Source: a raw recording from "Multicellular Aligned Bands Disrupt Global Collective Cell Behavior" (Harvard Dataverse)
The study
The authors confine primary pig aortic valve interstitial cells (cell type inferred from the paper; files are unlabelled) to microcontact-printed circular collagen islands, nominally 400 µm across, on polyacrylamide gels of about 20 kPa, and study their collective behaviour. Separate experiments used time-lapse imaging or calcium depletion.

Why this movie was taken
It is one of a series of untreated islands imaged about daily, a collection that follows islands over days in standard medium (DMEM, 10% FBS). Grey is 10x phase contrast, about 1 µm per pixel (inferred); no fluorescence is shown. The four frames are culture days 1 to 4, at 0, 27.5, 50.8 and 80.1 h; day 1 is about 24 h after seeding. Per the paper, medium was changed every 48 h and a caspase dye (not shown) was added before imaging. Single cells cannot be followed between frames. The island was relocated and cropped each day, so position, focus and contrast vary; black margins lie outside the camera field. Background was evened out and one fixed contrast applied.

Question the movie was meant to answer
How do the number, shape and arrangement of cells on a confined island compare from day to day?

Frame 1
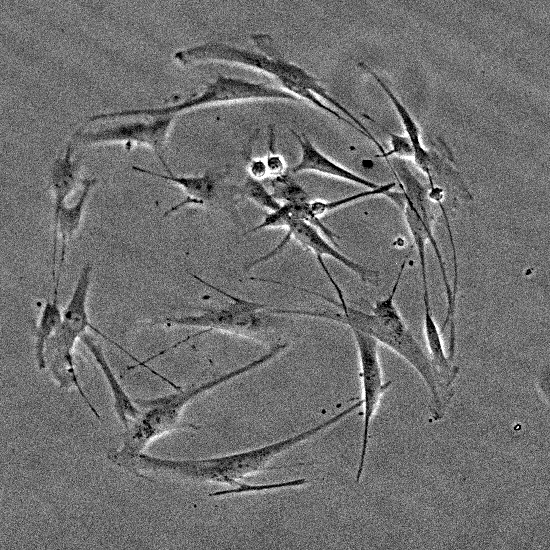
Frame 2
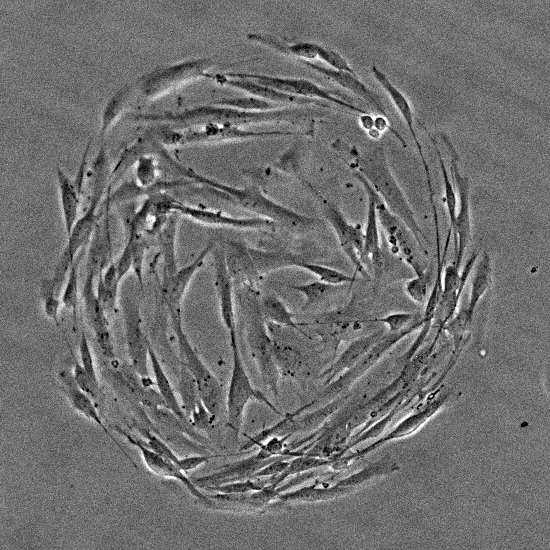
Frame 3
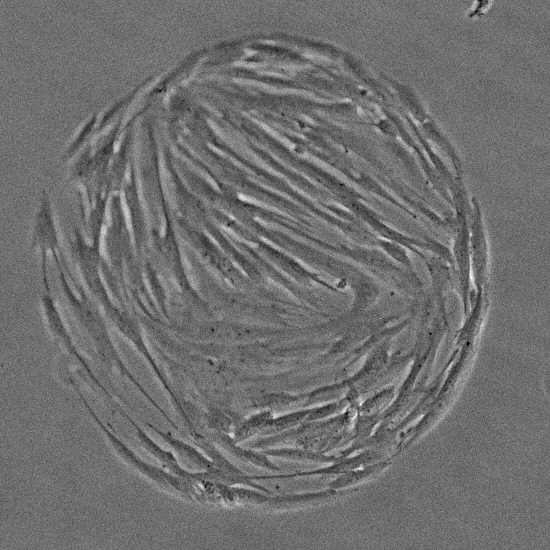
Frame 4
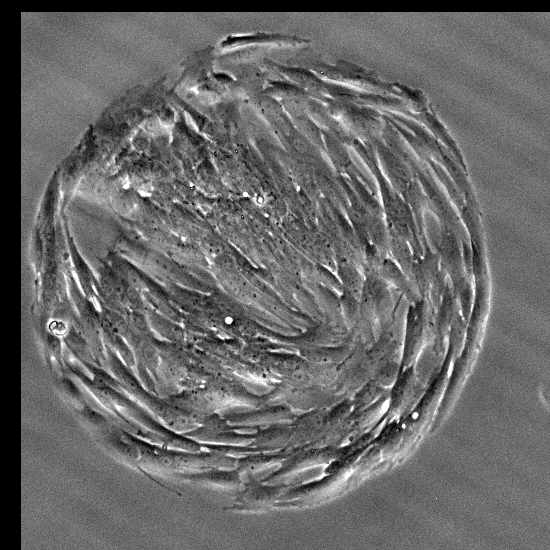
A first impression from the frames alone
The upper-left edge flattens inward by the time the fan appears, a day before the tissue there is disrupted. Frames: at 27 h, spindles at the upper left still reach the circle set by the rest of the rim. At 53 h the same stretch is nearly a straight chord, by eye some 20-30 µm inside that circle, and the fan converges on it. At 80 h the stretch is still straight and now carries the notch, a dark blurred ridge and disordered cells. Inference: the rim may have yielded first. Cells there would have been drawn into a converging fan, and failure would have followed at a site already weak. This reverses the usual reading, in which a half-turn defect causes the edge to open. Established: contractile cells bridging non-adhesive or lost-adhesion stretches form straight or inward-curved edges. Caveat: circles were fitted by eye, and the crop and focus differ between days.

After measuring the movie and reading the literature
The flattened edge did not measurably move inward
One side of this round patch of valve cells looks slightly flat on day 3, but its edge lies about where the cells stopped the day before, so the images do not show the rim giving way before the cells converge on it.

The tests that would settle this claim cannot be run: there is no collagen label to show the print, no image between 27 and 51 h, and only one island with this geometry. The paper could not be opened.

Valve interstitial cells here go from a sparse ring, to a fan converging on the upper-left rim at 51 h, to a disrupted sector with a dark ridge and notch at 80 h. The first reader proposed that the rim moved inward first and drew in the fan. The fan and the disruption are real, and the rim does look somewhat flat on day 3. Its inset is mostly 10-14 px against a whole-rim circle, 4-21 px across fits, plus a 34-40 px gap between two edge cells. A quarter of equally wide windows on the rim are as inset.

The inward movement itself is not found in this one island. With days 2 and 3 registered by an outside feature, the sector's median change is +4.5 px, outward. Over 125 trial shifts and rotations it stays between -6 and +13 px, and in the central part between -10 and +8; none reaches the claimed -20. The same measurement recovers artificial chords and real openings of 34-42 px. Against this, day-2 cells are sparse, single 5-degree bins swing from -22 to +33 px, and at 5 of 50 angles day-2 cells lay more than 5 px beyond the day-3 edge. A small pull of up to about 10 px remains possible. The by-eye circle, daily recropping and changed focus could by themselves have suggested a larger movement.

In sister islands, convergence was visible before the rim opened near its focus in 2 of 3. In 12-2, inset is near zero on days 1-2 while cells converge, then 14 and 34 px. In 24-1, two days of fan precede a cleft. The third, 28-2, does not fit: its band runs near vertical but its day-3 gaps lie off the poles, and the largest is filled again by day 4. So order is seen in two islands; cause is untested, and no general rule is claimed.

The nearest opened work reports contractile fibroblast islands retracting on soft substrates (PMC8478414); another cites defects forming before holes in epithelial sheets (PMC13469578). Nothing new is established here.

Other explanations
1. Print flat or under-inked here (one version of the main explanation, about 30% of the total): compatible with the stationary edge; island 12-2 is measurably non-circular (semi-axes 243 x 214 px). No collagen image.
2. A small inward pull of 10 px or less, with or after the fan: about 20%. Not excluded by; the larger claimed movement is.
3. Rim yields first and recruits the fan (first reader): about 7%. Needs an inset before the fan; both first appear in the same frame here, and 2 of 3 sister islands show the reverse order. Daily frames cannot rule out a brief earlier yield in this island.
4. Focus, crop or division-by-background artefact alone: about 8%. Could blur the day-3 edge by a few px; cannot make the fan or the day-4 notch.

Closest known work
Nearest opened: PMC8478414 (passages): fibroblasts on circular patterns; on soft substrates the monolayer retracts and cells aggregate to the centre, likened to active dewetting. Same: contractile confined sheet losing its edge. Differs: other cells; the passages read describe no local opening at a fan focus.
PMC13469578 (passages): model citing MDCK work in which orientation defects precede holes on soft gels and stress gradients can lead to rupture. Same: defect first, opening after. Differs: epithelial, interior holes, simulation.
Not opened, abstracts only: PMC8391736 (inward-curved actin arcs in single cells); PMC8767198 (calculated defect positions in confined geometries).
Source PMC10334361: could not be opened.
Left as new: nothing established; the edge-first order would have been new but is not supported.

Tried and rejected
Absolute insets from circle fits: depend on fit choice; sector-excluded fits give 12-35 px on day 2 at 100-140 deg, so between-day change was used. Sagitta and straightness fits: dominated by cell steps. Frame-4 landmark shift (dy 10) disagrees with the circle centre by about 8 px, so day 4 was computed both ways. Intensity tracer failed on frame 4. Circle fits to 12-2 (elliptical; ellipse used) and to all of 24-1 (side tongue; refitted on the round arc, a check, where day-1 edge at 110-140 deg still lies up to 24 px outside the fit). 12-2 days 1-3 debris agree within about 7 px where correlation exceeds 0.85. Rotation and shift sensitivity added.

